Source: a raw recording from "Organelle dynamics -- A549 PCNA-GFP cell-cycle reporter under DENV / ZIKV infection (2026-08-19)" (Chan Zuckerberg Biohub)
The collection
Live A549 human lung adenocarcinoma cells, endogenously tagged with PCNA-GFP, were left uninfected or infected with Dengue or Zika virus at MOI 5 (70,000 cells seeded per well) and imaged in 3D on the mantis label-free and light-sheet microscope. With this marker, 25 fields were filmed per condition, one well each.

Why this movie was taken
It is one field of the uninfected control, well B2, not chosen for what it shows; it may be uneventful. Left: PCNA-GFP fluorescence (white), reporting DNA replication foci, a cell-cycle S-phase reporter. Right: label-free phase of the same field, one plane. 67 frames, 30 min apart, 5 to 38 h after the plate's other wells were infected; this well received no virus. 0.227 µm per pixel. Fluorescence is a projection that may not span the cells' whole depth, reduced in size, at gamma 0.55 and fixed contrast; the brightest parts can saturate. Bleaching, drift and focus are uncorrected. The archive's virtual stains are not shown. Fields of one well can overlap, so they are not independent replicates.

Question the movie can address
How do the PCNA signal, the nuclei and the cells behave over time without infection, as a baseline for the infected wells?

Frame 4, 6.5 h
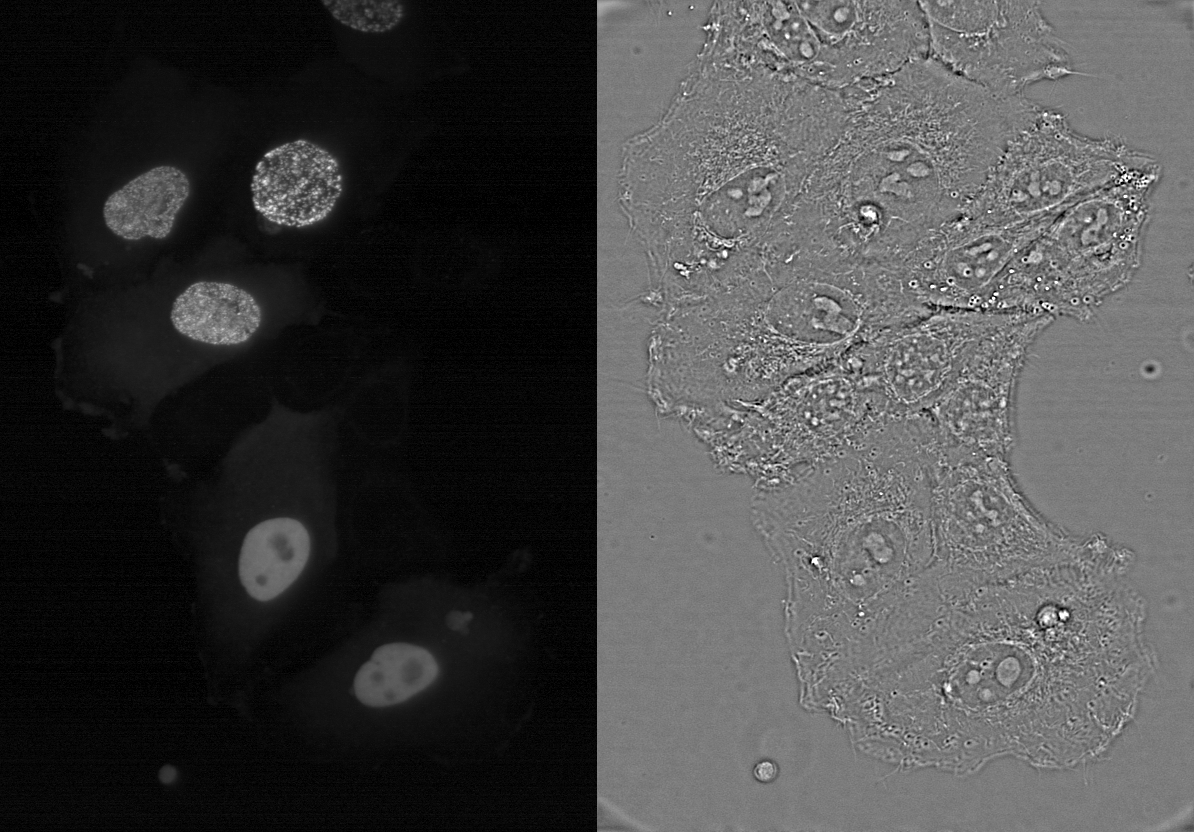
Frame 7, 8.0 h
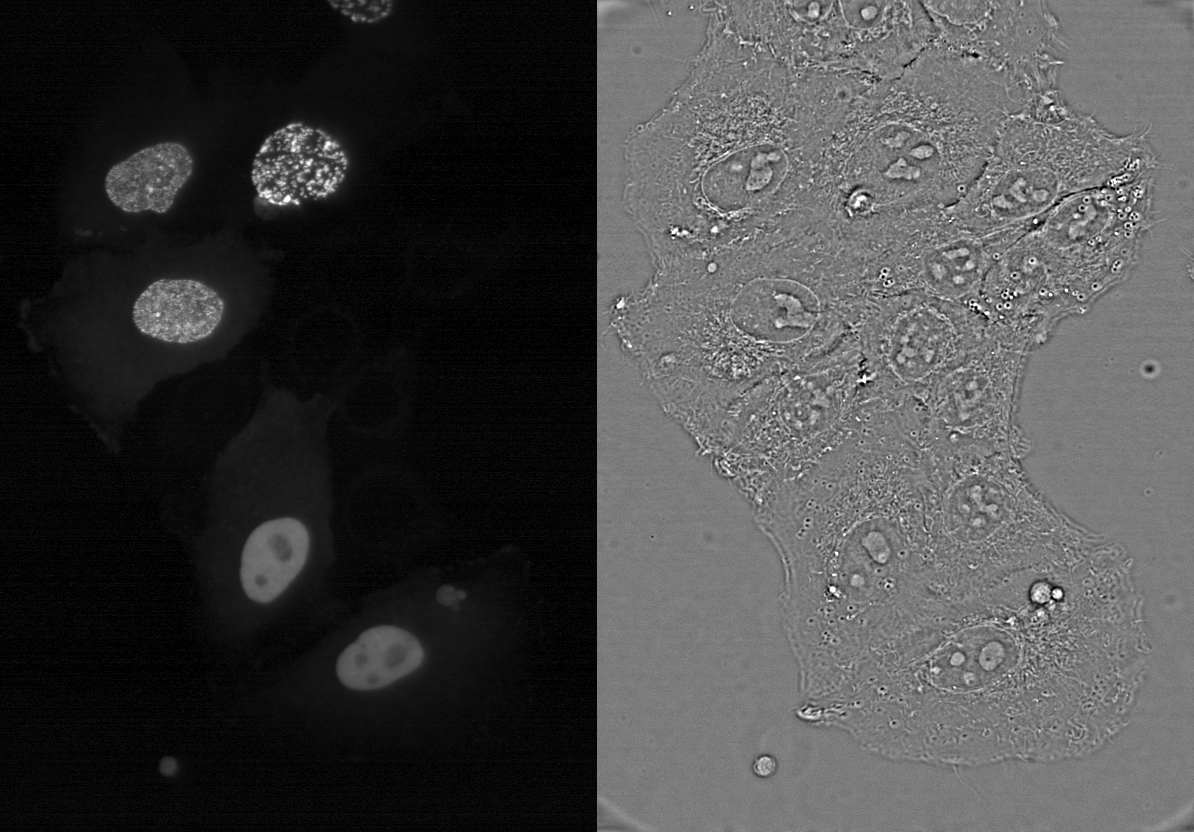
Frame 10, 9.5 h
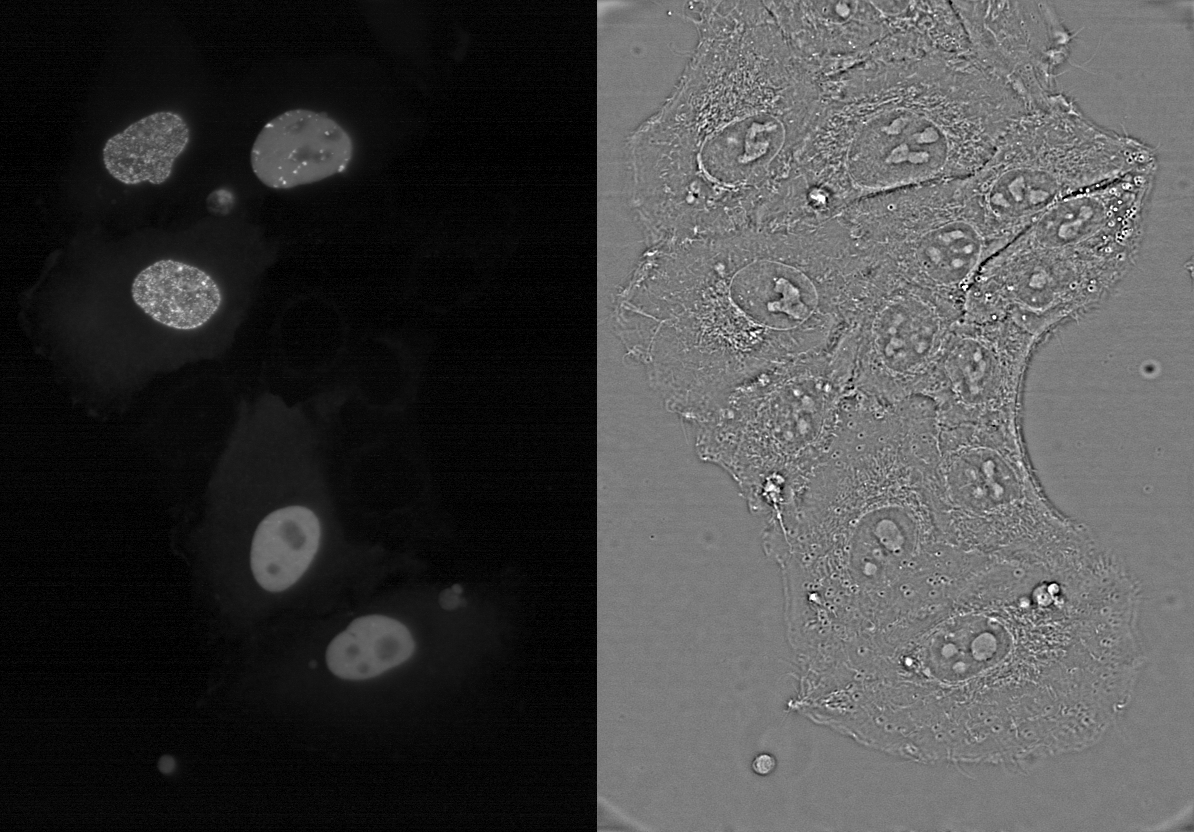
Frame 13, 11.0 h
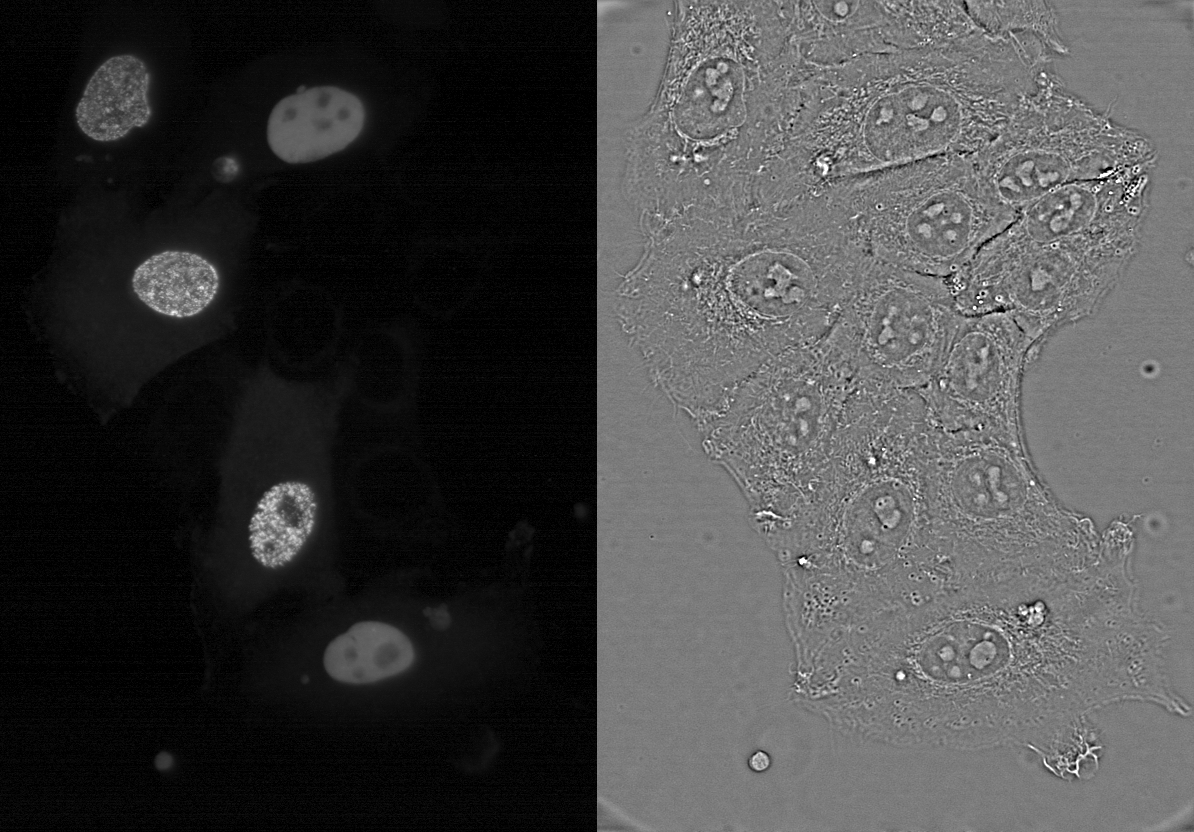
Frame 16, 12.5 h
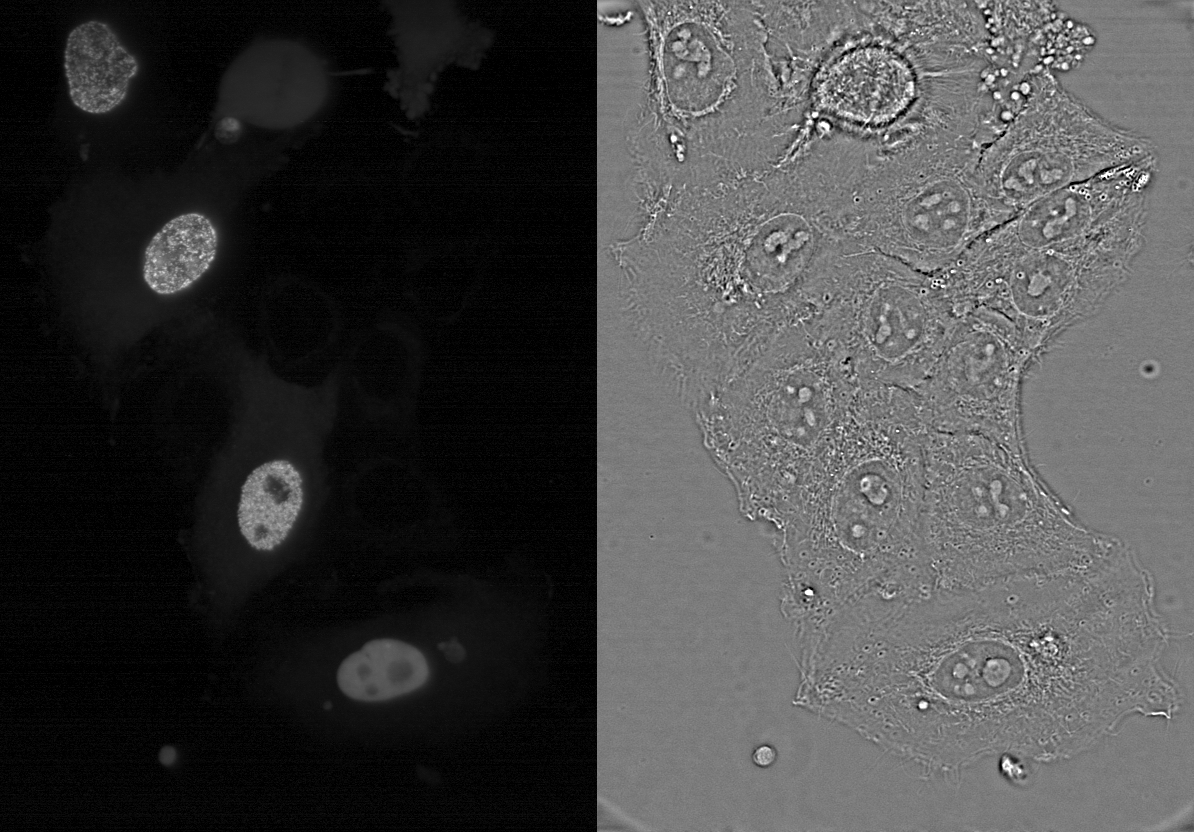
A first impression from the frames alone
The late replication stage takes a similar time in every nucleus, while the fine-speckled stage before it is long and variable. Seen: from the first clear coarsening to bulk clamp unloading takes roughly 3.5-5 h in all five nuclei (about 5.5-9.5, 13-16.5, 14.5-18.5, 25-30 and 34-38 h). The fine-speckled stage lasted about 14-15 h in the two with a known onset and at least 8-9 h in two others. Inference: the long S phases here may come from a slow early-to-mid stage, not a uniformly slow fork rate, with mid S acting as a switch after which the programme runs at a fixed pace. The coarsening start is a visual judgement and the sample is five.

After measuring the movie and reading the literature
Late DNA-copying stage is short, not fixed length
In 17 uninfected lung cancer cells, DNA copying typically showed about 13 hours of finer replication spots and then about 3 hours of rapidly coarsening spots, but that last stage ranged from 2.3 to 6.6 hours, so a fixed-pace ending is not shown.

What the images cannot test comes first: fork speed, origin firing and any switch mechanism are untested, there is no second uninfected well, and the test of a break against a smooth ramp came out even (7 of 17 each way, 3 ties).

The biology behind the observation is seen. In 5 of 5 followed nuclei PCNA foci coarsen and then vanish. The two nuclei of the main movie with a visible onset spend 20 and 18 h in S, about 13.5 and 14.4 h of it before the faster coarsening.

The uniform ending is not confirmed. The five late stages measure 2.4, 3.9, 2.25, 6.5 and 3.6 h; only 2 of 5 lie in the claimed 3.5-5 h, and one start precedes the movie.

I pooled 17 complete S phases from five control fields of one well. The late stage has a median of 3.25 h (2.25-6.6), the earlier stage 12.9 h. In hours, the earlier stage varies more, and holds 93% of the covariance with S length; this also holds in the 13 nuclei with S below 19 h (SD 1.41 v 0.52 h, p=0.002). These results favour the first reader. In proportion to its length the late stage is no steadier (CV 0.34 v 0.30, p=0.45). Dropping the 25.5 and 30 h nuclei makes the spreads in hours equal (p=0.82) and the late stage relatively more variable (p=0.0006), because two 20 h nuclei take about 6.5 h to finish. Early and late lengths are uncorrelated (rho 0.13 and 0.25), which is the fair comparison since a part always correlates with its total (PMC6423720). Rescaling by S length aligns endings better than clock time in 15 nuclei (p=0.0085) but not in the 13 (p=0.18). Neither a fixed timer nor uniform stretching is established.

Could the data handling have made this? A nucleus that never replicates keeps flat texture for 67 frames while it dims by a third, so bleaching does not create coarsening. Projection, gamma and clipping could shift the apparent start of coarsening, and the mean late length moves from 2.7 to 7.4 h with the marker. Half-hour frames limit a 3 h stage.

The nearest opened paper, PMC3447815, times HeLa substages and finds late S the longest with similar relative spread in each. Granularity peaking at the end of S is a known S/G2 marker (PMC5464964). Papers were read in passages, not whole. What is left is a baseline for these 17 A549 nuclei: S of 14-20 h in 15 of 17, ending in about 3 h of fast coarsening in 13 of 17.

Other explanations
1. Fixed-pace late programme after a mid-S switch (first reader). FOR: 93% of S-length covariance is early; late SD 0.52 v 1.41 h in 13 nuclei; the 25.5 h nucleus finishes in 2.25 h. AGAINST: the flat late-on-total slope (0.07±0.07, n=17) rests on two outliers, one with an unresolved hinge (SE about 2 h); without them slope 0.47 (CI 0.00-0.66), since both 20 h nuclei take about 6.5 h; a break is no better than a smooth ramp. About 15%.

2. Uniform stretching. FOR: curves rescaled by total S align better than clock time (SD 0.061 v 0.077, permutation p=0.0085, n=15). AGAINST: p=0.18 for S<19 h; early and late lengths are uncorrelated (rho 0.13, p=0.62, n=17; 0.25, p=0.37, n=15). About 15%.

3. Artefact of visual judgement, projection or display. Explains the claimed uniformity (one start precedes the movie; late length depends on threshold), but not the coarsening, since the non-replicating control is flat.

4. Light stress lengthening S. No unilluminated control, so untested; S onset time does not predict S length (rho -0.21, p=0.42).

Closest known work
NEAREST: PMC3447815 (opened, passages): HeLa PCNA chromobody, n=15, early 86±6, mid 102±7, late 244±17 min (SE). Same: S substages timed in single live cells. Differs: synchronised cells, location-based stages, late is the longest. From those SEs each stage has a CV of about 27% (my calculation), so late was not relatively fixed there either.

PMC5464964 (opened, passages): endogenous PCNA granularity rises with growing foci to a maximum at the end of S, used to call S/G2. Same curve; no substage variance in the passages read.

PMC11239516 (opened, passages): replication speed rises through S in RPE-1 and is limited by transcription early. A possible reason for a slow early S; by sequencing, not stage length.

PMC6423720 (opened, passages): whole phases uncoupled, Erlang durations; warns that a part correlates with its total. No S substages in the passages read.

PMC4945867 (opened, passages): Arabidopsis, dotted about 60 and speckled about 80 min.

PMC5077699 (abstract only): mitosis insulated from upstream variation; different phase. PMC7360579 (abstract only): E2F sets S length mainly through fork speed.

LEFT AS NEW: only the A549 numbers (about 13 h then 3 h in 17 nuclei of one well).

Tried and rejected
First segmentation run returned nothing; rewritten. Hinge on texture, its logarithm and p99, four absolute and two relative thresholds disagree on late length, so no length is marker-free. Results with and without the 25.5 and 30 h and the 20 h nuclei change sign or significance; all are reported. Left-censored nuclei were left out of the variance tests: their hinges are often 2-4 h but reach 6.8, 7.3 and 9.4 h in three. Field overlap: four candidate track pairs, none with both members among the 17, and three mismatched in texture; the fourth was not resolved. Area, brightness and onset time predict neither S nor late length. Track identity within S was checked by eye only for the galleried nuclei, otherwise by area and displacement jumps. Dengue fields not opened.

